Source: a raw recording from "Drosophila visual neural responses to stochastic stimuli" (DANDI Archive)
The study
The authors altered ion channel expression in single cell types of the fly motion-detection circuit to ask how the timing of excitatory and inhibitory inputs relates to the speed tuning of direction-selective T4 (light edges) and T5 (dark edges) neurons.

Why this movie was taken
It is one of many recordings collected to compare T4/T5 responses between manipulated and control flies; it was not chosen for what it shows and may be uneventful. By its label, this female is a genetic control: slo overexpression transgene, no target cell type. Two-photon imaging (930 nm) in the optic lobe of a living fly; T4 and T5 express GCaMP6f, brighter when calcium rises. Left: fluorescence, fixed contrast. Right: dF/F against each pixel's 25th percentile in this clip, -36.8% (black) to +285.8% (white), dim pixels damped. The clip covers 0 to 59.69 s, 195 frames, each averaging 4 raw frames (780 of 12762), about 0.31 s apart assuming 13 Hz (the series header says 3 Hz, taken as an error). Scale not recorded. The session included isolated bars, but stimulus times in this clip are not stored. Stored frames appear motion-corrected, which can leave black margins and jumps; stripes or uniform flicker are probably stray stimulus light. Bleaching is uncorrected.

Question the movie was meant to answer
Where and when, if at all, does T4/T5 calcium change in this control fly during the visual-stimulus session?

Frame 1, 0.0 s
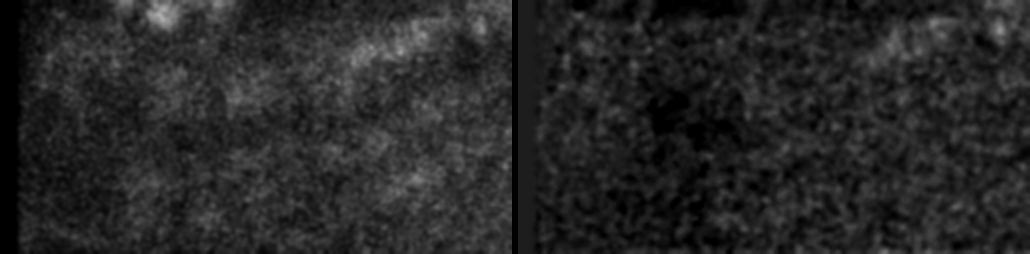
T4 and T5 neurons are the fly's first strongly direction-selective cells. T4 dendrites in the medulla compare light-edge signals from neighbouring points in visual space, and T5 dendrites in the lobula do the same for dark edges. Excitatory and inhibitory inputs arriving with different delays make each cell favour one direction, and its axon reports the result to one of four lobula plate layers. Depolarisation opens voltage-gated calcium channels, so GCaMP6f follows each response, smoothed over several hundred milliseconds. The study shifts input timing by altering channels such as slo, a calcium-activated potassium channel that helps repolarise neurons. Here the slo transgene has no driver to target it, so the circuit should process motion normally.

At the start, most of the T4/T5 neuropil is near resting calcium: fluorescence is dim and grainy, with dF/F low almost everywhere. One elongated band of neurites is brighter and also modestly above its own baseline, so these processes probably hold some extra calcium, perhaps from recent or ongoing visual drive. The brightest cluster, at the tissue edge, shows no matching dF/F rise, so it probably reflects dense or strongly labelled processes. The patch in the close-up sits below its usual level, which hints that it will be more active later. One frame cannot separate axon terminals from dendrites.

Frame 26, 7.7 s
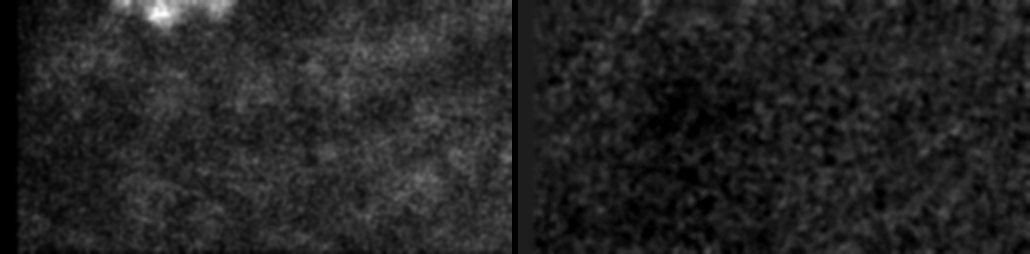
A brief T4/T5 response is probably passing as the clip opens, and the neuropil then rests for several seconds. The band that was raised at the start strengthens to about 50% dF/F at 0.3 s, and the processes it meets at the tissue corner reach about 155%. Both fall below 15% by 1.2 s, a decay fast enough for calcium channels closing, calcium being pumped out and GCaMP6f releasing it. By 0.3 s the edge cluster is fully in view and the tissue has barely moved, so calcium explains this peak better than displacement. Two other flies recorded in the same kind of session also show a small peak at this time, which favours a visual cause.

At 3.7 s a weak oblique streak of neurites rises in dF/F while the edge cluster loses about half its fluorescence and dark margins open; all of this is gone by 4.9 s. Opposite changes like these suggest the brain briefly shifted, probably bringing different processes into focus, though a small calcium signal could be hidden in it. From 4.9 to 7.7 s no group stands out, and the patch below its baseline stays about 15% under it.

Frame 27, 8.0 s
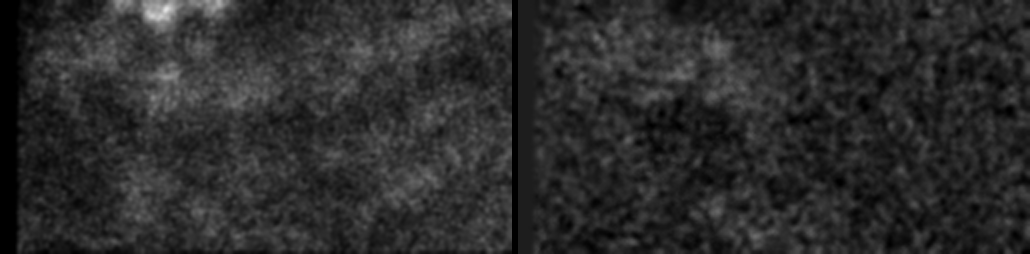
A T4/T5 calcium response is probably starting. A band of neurites just inside the tissue edge brightens within one 0.31 s frame, from slightly below its own baseline to about 40% above it, with a weaker patch near the opposite border and a small rise across much of the rest. An onset this quick is possible for GCaMP6f when visual drive depolarises many T4/T5 processes together and opens their voltage-gated calcium channels. Because these cells are arranged retinotopically, a rise limited to part of the neuropil could mean that something has appeared or moved in the part of visual space they view. Several other flies recorded in the same kind of session begin to respond within about a second of this time, which favours a shared visual event over a chance brain movement.

Movement may still contribute: the edge cluster dims by about a tenth and its dF/F falls beside the rising band. However, neither the cluster nor the far tissue is displaced by more than a pixel or two, far less than at 3.7 s. The patch just deeper than the band rises too but remains slightly below its baseline, so the response is strongest nearer the edge.

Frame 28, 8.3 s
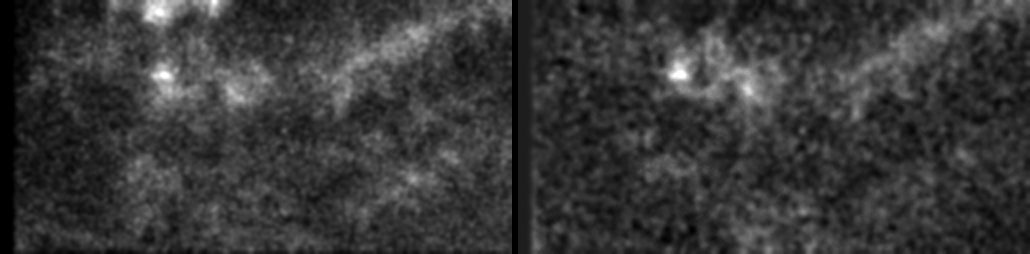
Calcium now rises steeply in several separate groups of T4/T5 processes at once. Two compact clusters just inside the tissue edge grow out of patches that were already raised at 8.0 s and reach about 115% dF/F on average, with one spot near the top of the range. An oblique band of neurites rises to about 55%, a patch at the opposite border does the same, and the deeper tissue follows more weakly. A visual event covering much of the field, such as the appearance of a bar or a change in brightness, has probably made fast excitation outweigh inhibition and opened voltage-gated calcium channels in all these cells; the stimulus itself is not recorded. The compact clusters could be axon terminals or dendritic tufts.

Movement is not excluded: the dark margin has narrowed and the processes look sharper, so a shift in focus could exaggerate the rise. Unlike at 8.0 s, though, the edge cluster brightens back to its usual level as they rise, and it moves by only a pixel or two. Whether the rise decays in place will help separate the two.

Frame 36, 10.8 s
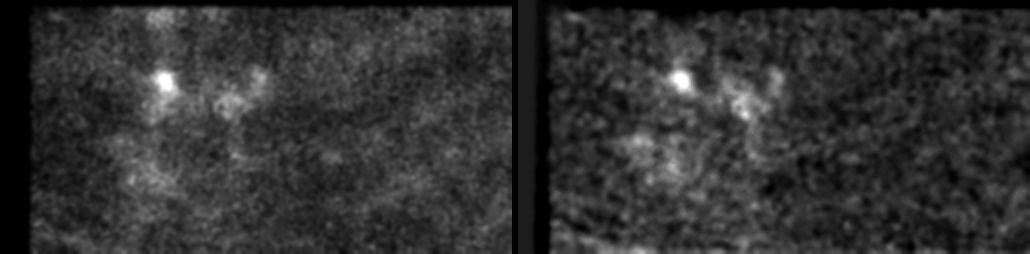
The T4/T5 groups that rose together now follow separate time courses, which supports local calcium signals in at least some of them. The oblique band of neurites strengthens until 8.6 s, when its end at the tissue corner peaks above 110% dF/F, and then falls to about 20% by 9.2 s, while the edge cluster stays bright and in place. Decay in place within about 0.6 s fits a brief depolarisation, after which calcium is cleared and GCaMP6f releases it. The stimulus driving it may have left those cells' receptive fields or stopped changing there.

One compact cluster stays near 100% throughout, and its neighbour falls by about half by 9.2 s before rising again, most clearly from 9.8 s. A deeper patch climbs gradually and almost without interruption, from about 40% at 8.3 s to about 80% at 10.8 s, as if its cells were receiving steady drive while the band's drive was brief.

From 10.2 s the edge cluster dims and shifts as the margins widen, so tissue movement may account for some of the last brightening in both clusters. The persistent cluster could also reflect a labelled process staying in focus rather than sustained calcium.

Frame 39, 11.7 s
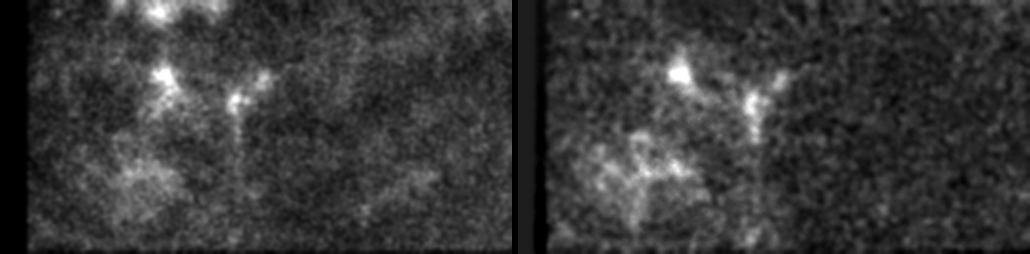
Calcium activity is probably spreading through the deeper T4/T5 processes while the two compact clusters stay active. The deeper patch, moderately raised at 10.8 s, brightens and widens over about 0.9 s into a branching network with a new extension on its outer side. Several neighbouring neurites are probably being depolarised, though their overlap prevents counting cells. The second cluster now resolves into a forked process with a thin stalk running deeper, which rises above baseline mainly near the fork. This looks like calcium filling connected branches of one or a few neurons.

The edge cluster returns to view without a matching dF/F rise, so the tissue has moved back, yet both clusters stay high. This weakens the 10.8 s suggestion that displacement drove their brightening, although refocusing may still sharpen the stalk. The first cluster has been raised for over 3 s, longer than one brief GCaMP6f transient usually lasts, so its drive is probably sustained or repeated. Activity now overlaps between groups rather than simply passing from one to another.

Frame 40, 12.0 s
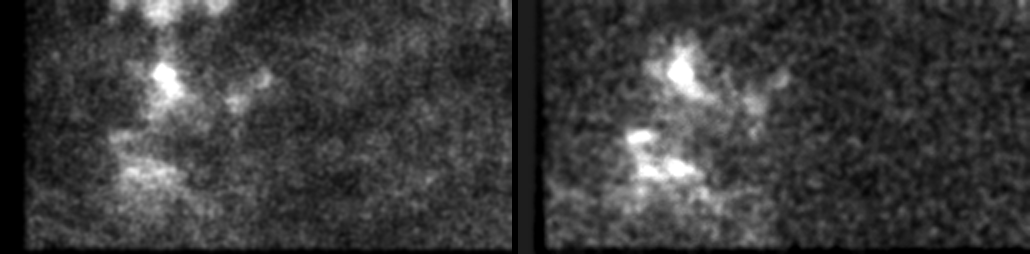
Calcium climbs further in the first compact cluster, to about 210% dF/F, and in the deeper network, from about 115 to 180%, as the activity shifts inward from the network's outer extension. That extension was strongest at 11.7 s and is now fading, just as three spots in the network, already faintly raised, brighten strongly in the same places. This order fits drive passing from one set of T4/T5 cells to their neighbours, as when an edge moves across adjacent receptive fields and opens calcium channels in each set in turn. The stimulus is not recorded, but most other flies recorded in the same kind of session also approach a peak around this time. The spots could be varicosities or branch points where calcium or GCaMP6f is concentrated.

The fork dims sharply and its stalk disappears within one frame. Losing a whole stalk in 0.31 s is fast for GCaMP6f, and a dark margin opens at the far border in this frame, so a slight shift or focus change is a likelier cause than falling calcium. It leaves open whether calcium fills the fork's connected branches: the stalk may only have passed through focus. The edge cluster keeps its brightness, so the growth of the first cluster and network is not explained by sideways movement.

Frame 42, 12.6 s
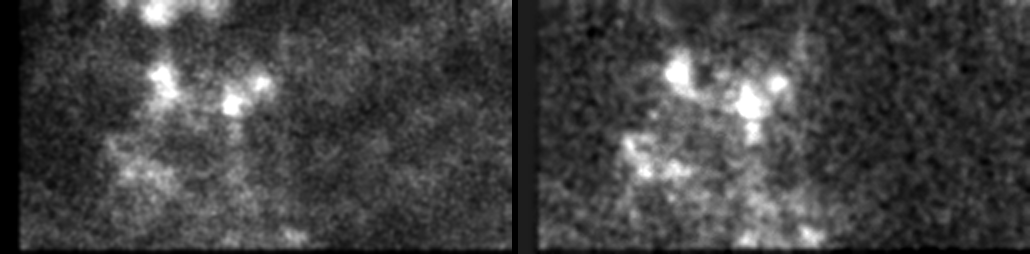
A wave of calcium crosses the T4/T5 processes from the network's outer side to the far border beyond the fork's stalk. The outer extension peaked at 11.7 s, the network and first cluster are highest at 12.0 to 12.3 s, and at 12.6 s the fork reaches about 255% dF/F as a new patch at the border jumps to more than 150% at its outermost spot. The wave covers about two-fifths of the imaged width in 0.9 s. Brain movement in these frames is only a few pixels, so it cannot carry activity that far. The simplest reading is an edge moving across visual space and driving retinotopically neighbouring T4/T5 cells in turn. Five other flies recorded in the same kind of session peak between 12.3 and 13.2 s, some with a similar ordered spread, which makes a shared visual stimulus likely.

The fork's arms and stalk returned in the same places at 12.3 s, so its one-frame dip at 12.0 s was probably a focus change, not calcium clearance. A faint rise continues below the stalk toward the border. If these belong to the same neurites, calcium is raised along their length, but no continuous connection is visible.

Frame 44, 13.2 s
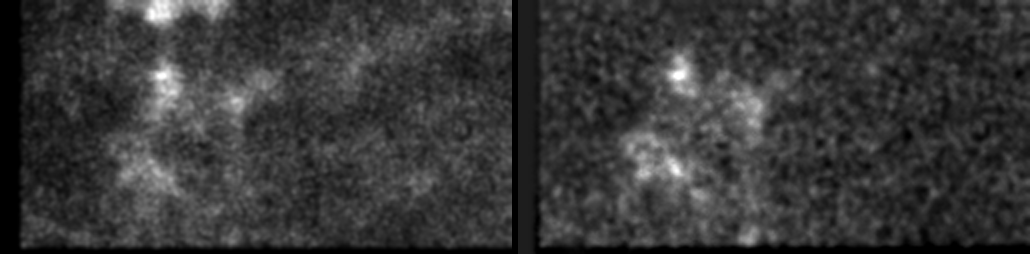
Calcium is probably falling in all the T4/T5 groups the wave has crossed, fastest in the last ones reached. Between 12.6 and 13.2 s the far-border patch loses most of its rise and the fork falls by half, from about 255 to 125% dF/F, while the first cluster and the deeper network lose roughly a third and a quarter. A fall over about 0.6 s fits weaker excitation, closing of voltage-gated calcium channels, calcium removal and GCaMP6f unbinding. The short border response suggests the stimulus has already left those receptive fields. At 12.9 s the fork's body still joins a sharply resolved, continuous stalk, which strengthens the case that fork and stalk belong together. By 13.2 s the stalk and outer arm have dimmed but are still clearly above baseline.

The first cluster shrinks to a bright core, and the network keeps one raised spot near its inner end. These sites may still be driven or simply clearing calcium later. The edge cluster barely moves, favouring calcium decay, but the fork and stalk also lose sharpness at 13.2 s, so a small focus change may have quickened their loss.

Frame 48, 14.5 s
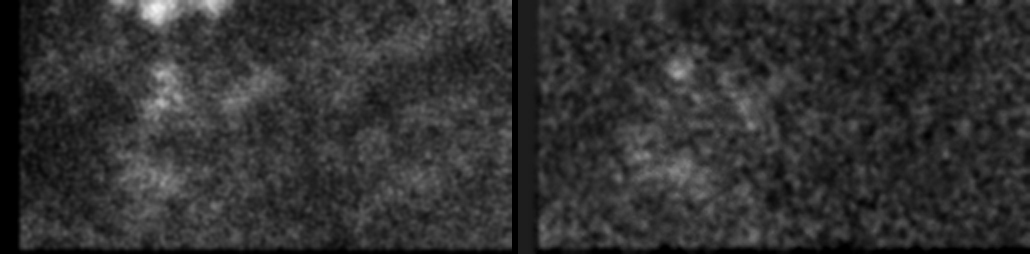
Calcium is now falling in all the active T4/T5 groups, so the strongest part of the episode that began near 8 s is probably over. The first cluster, fork and deeper network fade in place over about 1.3 s to roughly 60% dF/F each, a quarter to a third of their peaks, while the edge cluster stays bright and nearly still. This gradual, shared decline fits visual drive weakening: voltage-gated calcium channels close, pumps clear calcium and GCaMP6f releases it. None of the groups has yet returned to the level it held before 8 s, so weak drive or slow clearance still holds calcium up. Other flies recorded in the same kind of session decline over the same period.

The fork and its stalk sharpen again at 13.5 s, then fade over the next second, so part of their dimming at 13.2 s was a brief dip, probably a focus change. At 13.5 s a nearly continuous raised line joins fork to border, strengthening the case for one neurite or a bundle with calcium raised along its length. A brief renewed depolarisation could also explain that return.

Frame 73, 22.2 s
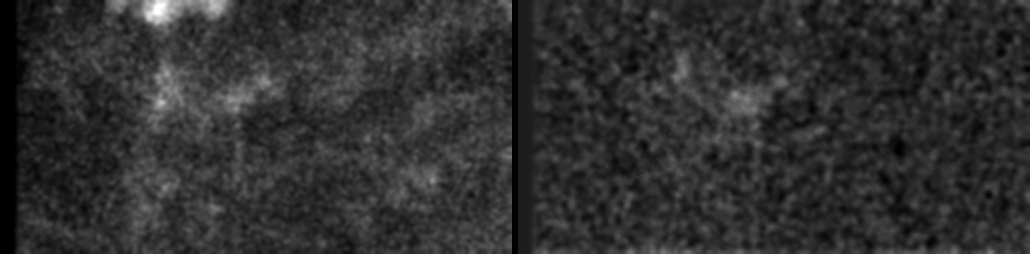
The T4/T5 processes settle onto a raised plateau rather than returning fully to rest. The first cluster and deeper network fall to about 40 to 50% dF/F by 15.1 to 15.7 s, then stay near 40 to 65% and 25 to 45%, well above their level before 8 s. The whole field also stays about 20% up. The forked process recovers abruptly between 15.7 and 16.0 s, from about 50 to 110%, with its outer arm and upper stalk. It then stays at roughly 75 to 105% through 20.9 s and weakens by 22.2 s. Most other flies recorded in the same kind of session also hold a plateau over this period, so sustained visual input, perhaps a pattern that has stopped moving, probably keeps weak drive on these cells. The stimulus is not recorded, and stray stimulus light could add to the field-wide part.

A one-frame jump is fast even for GCaMP6f. The tissue margins shifted at about 15 s and recovered just before it, so the fork was probably raised throughout and dropped briefly out of focus. The slower weakening after 20.9 s is shared with the field, which favours falling calcium at the end.

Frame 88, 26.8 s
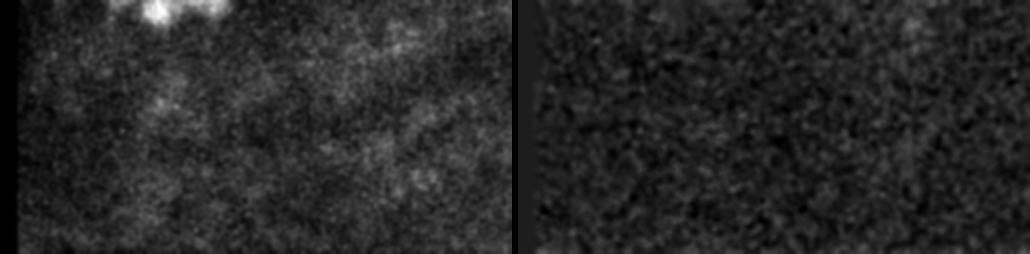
A second wave of calcium crosses the deep T4/T5 processes in the same direction as the one near 12 s, after which the neuropil settles to rest. It starts beside the network at 23.7 s, brightens processes between network and stalk by 24.3 s, and reaches the far border at 24.6 s. There a branched patch averages about 120% dF/F, with one spot near the top of the range. By 24.9 s only its outer part remains, and by 25.2 s little is left. The wave covers about a third of the imaged width in 0.6 to 0.9 s, and the fork rises to about 70% as it passes. An edge crossing neighbouring receptive fields would drive the cells in this order. Five other flies recorded in the same kind of session peak between 24.3 and 25.8 s, so a shared visual stimulus is likely. The border's branching form suggests terminals or dendritic tufts.

The tissue moves by only a pixel or two in these frames, so movement cannot carry the activity. The diffuse plateau then falls over about 3 s, as if the drive has ended and calcium is being cleared. At 26.5 s a small patch near the tissue edge, well to the side, rises to about 40% and is still raised at 26.8 s.

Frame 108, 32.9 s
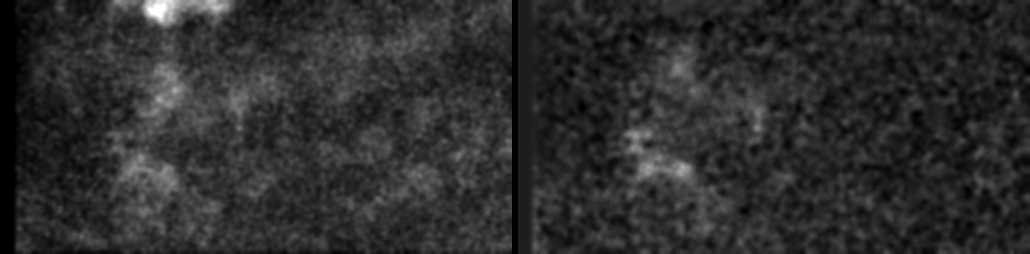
Calcium rises twice in the first cluster, the deeper network and, more weakly, the fork, the same T4/T5 groups that were active from 8 s. The neuropil is quiet until about 27.7 s. The network then climbs to about 45% dF/F at 29.5 s and the first cluster to almost 40%, but both decline, and at 31.4 s the first cluster is back at baseline and the network almost so. This first rise has no consistent counterpart in other flies, so it may be spontaneous or depend on what these particular cells view.

A second rise begins at 32.0 s. By 32.9 s the network has sharpened into compact, curved spots at about 70%, while the first cluster and the fork's stalk rise with it to 50 to 55%. Other flies recorded in the same kind of session also begin to respond between about 32 and 33.5 s, so a visual event probably opens voltage-gated calcium channels here. The spots could be terminals or dendritic branches of cells viewing adjacent points in space.

The far side of the neuropil changes little, which argues against stray light as the main cause. The edge cluster is nearly steady, although the processes look sharper at 32.9 s and refocusing may exaggerate the latest rise.

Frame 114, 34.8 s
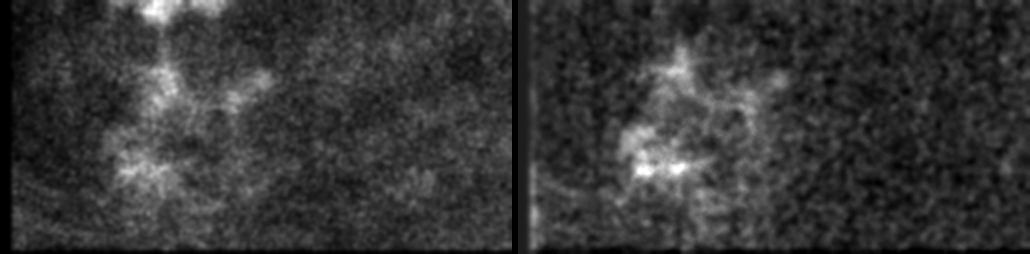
Calcium stays raised in the first cluster, fork and network, and a new wave starts to cross them in the opposite direction to the earlier ones. The three groups hold about 70 to 100% dF/F from 33.5 s, as if under sustained drive. At 34.2 s a patch deeper than the fork, on the side away from the network, jumps to about 85%. At 34.5 s activity has moved to the processes below the fork's stalk, making a nearly continuous band with it, and the patch is fading. At 34.8 s that band fades in turn and the network leaps from about 85 to 145%, with the first cluster close behind.

This order, fork side first and network last, is the reverse of that near 12 and 24 s, as if an edge now moves the other way across visual space. The processes answering it could belong partly to cells with the opposite preferred direction. The stimulus is unknown, but most other flies recorded in the same kind of session peak at 33.8 to 35.1 s.

The edge cluster stays bright and the tissue moves by no more than about three pixels, far less than the distance crossed. Movement therefore adds little, although it may sharpen single processes such as the thin link to the edge cluster.

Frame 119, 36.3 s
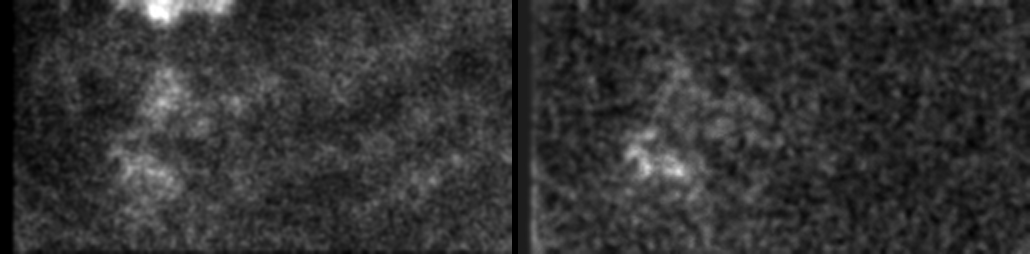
Calcium peaks at 35.1 s as the wave reaches the network, then declines, with the network outlasting the rest. At the peak the network's curved spots join into one bent process averaging about 190% dF/F, and the first cluster reaches about 160%. The fork, on the side the wave left first, peaked by 34.5 to 34.8 s at about 100%. This order continues the spread from the fork side to the network side, as an edge moving across neighbouring receptive fields would produce.

The fall is steep by 35.4 s, then slower. By 36.3 s the first cluster is near 60% and the fork near 50%, while the network is still almost 100%. A strong drive ending, followed by calcium clearance and GCaMP6f unbinding, would give the early drop. Weak continuing input, or more calcium to clear, could hold the network up and keep the other groups from reaching baseline.

The far side stays low. The margin shifts slightly and faint surrounding tissue near the network also rises at 35.1 s. This could be out-of-focus calcium or a small movement, which might sharpen the peak and its first drop.

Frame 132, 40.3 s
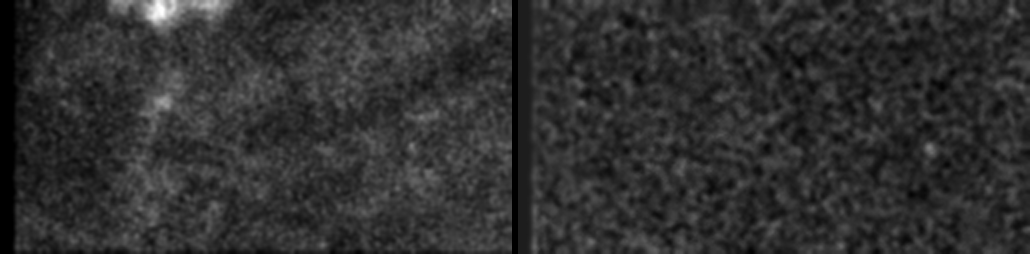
The network loses most of its remaining calcium, ending the strong response that peaked at 35.1 s, but the neuropil does not return fully to rest. The network falls from about 95% dF/F at 36.3 s to 60% at 37.2 s, 35% at 39.1 s and 25 to 30% at 40.3 s. Its outer arm fades first, while a spot on the inner arm lingers faintly to 38.2 s. The edge cluster stays in place, so calcium removal and GCaMP6f unbinding explain this gradual fall better than sideways displacement.

The decline takes about 4 s, longer than GCaMP6f usually needs after a brief response, so weak input probably continued for part of it. Slower clearance at that site could also contribute.

From 39.1 s no group stands out, yet the whole field stays about 20% above its level before 8 s. Other flies recorded in the same kind of session hold a similar plateau, so weak, widespread drive from a continuing stimulus is likely, although diffuse stray light could add to it. At 40.3 s a thin process below the edge cluster sharpens without a dF/F rise, probably a slight focus change. A tiny raised spot on the far side appears only in that frame, too little to call a response.

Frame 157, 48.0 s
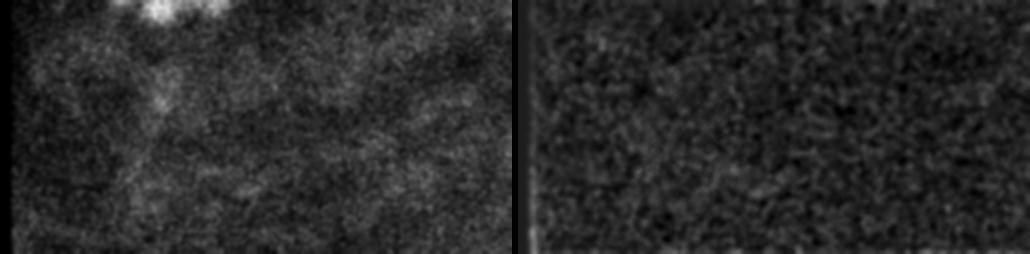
A strong, brief wave of calcium runs through deep T4/T5 processes from below the fork toward the network, on a background that had shown no local events since about 39 s. At 46.5 s a patch below the fork's stalk leaps to about 165% dF/F within one frame. At 46.8 s two compact spots along a zigzag process are near the top of the range. At 47.1 s the activity has reached the network side, and at 47.4 s a weaker streak lies at its outer end while the first patch has mostly faded. The wave covers about a quarter of the imaged width in 0.9 s, in the same direction as the one at 34 to 35 s and opposite to that at 24 s. An edge sweeping across neighbouring receptive fields would drive the cells in this order. Most other flies recorded in the same kind of session peak at 46.8 to 47.4 s, which supports a shared visual stimulus.

The spots are probably terminals, varicosities or branch points. They remain faintly raised at 47.7 and 48.0 s, consistent with late calcium clearance. The tissue moves by no more than about two pixels, so movement cannot explain the spread. The field-wide plateau also begins to fall, from about 24 to 9% by 48.0 s, as if widespread drive is ending.

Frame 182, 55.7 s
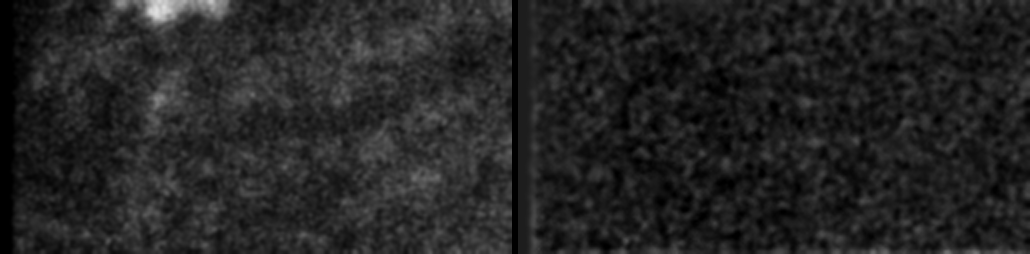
Most T4/T5 processes return to rest and stay there, apart from one local rise. The faint trace at the deep spots fades by about 50 s, consistent with late calcium clearance after the wave at 46.5 to 47.4 s. The diffuse plateau falls with it, from about 9% dF/F at 48.0 s to near zero by 52 s. This is the level the field held before 8 s, and the edge cluster is about as bright as it was then, so bleaching contributes little. The plateau fell in a similar way after the wave at 24 s, and other flies recorded in the same kind of session also fall after about 48 s. Widespread visual drive has probably ended and calcium is being cleared. The slow fall fits this better than stray light switching off.

From 50.5 s a small patch just inside the tissue edge, well to the side of the edge cluster, rises to about 60% at 50.8 s, stays raised past 51.7 s and is nearly gone by 53.2 s. The same patch rose at 26.5 s. Depolarisation of one or a few neurites could produce this, perhaps spontaneously, since it comes after the shared response has ended. Processes on that side also sharpen at 50.5 s, so refocusing may contribute.

By 55.7 s no group stands out, and the circuit is probably between effective stimuli.

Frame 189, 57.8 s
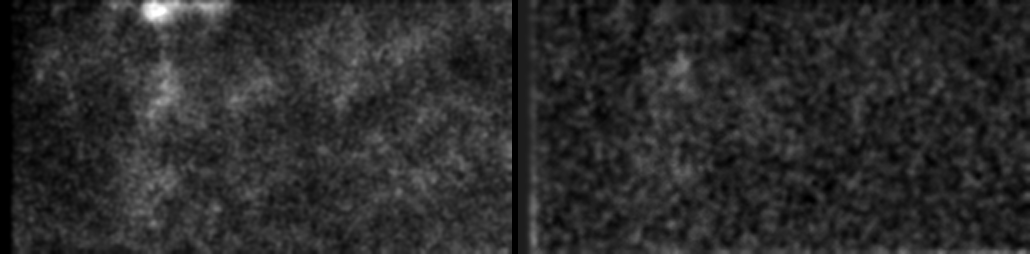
After about 8 s of rest the T4/T5 neuropil begins to respond again. The first cluster starts upward at 56.6 s. At 56.9 s the whole field rises within one frame from near zero to about 18% dF/F, with raised patches in the oblique band and on the far side, and at 57.2 s the band reaches about 45%. The band and far side mostly fade by 57.5 s, while the first cluster strengthens to about 45% by 57.8 s, with weaker rises in the network and fork.

This resembles the onset at 8 s, when the band also answered briefly while the first cluster stayed raised. A visual event covering much of the field, opening voltage-gated calcium channels in many T4/T5 cells at once, would explain it. Most other flies recorded in the same kind of session also begin to respond between about 57 and 58.5 s. The stimulus is not recorded, and stray stimulus light could add to the field-wide step.

A focus change is less likely to be the main cause: the edge cluster thins slightly at 57.2 and 57.8 s and the processes below it sharpen, but it moves by only a few pixels and the first cluster's rise persists.

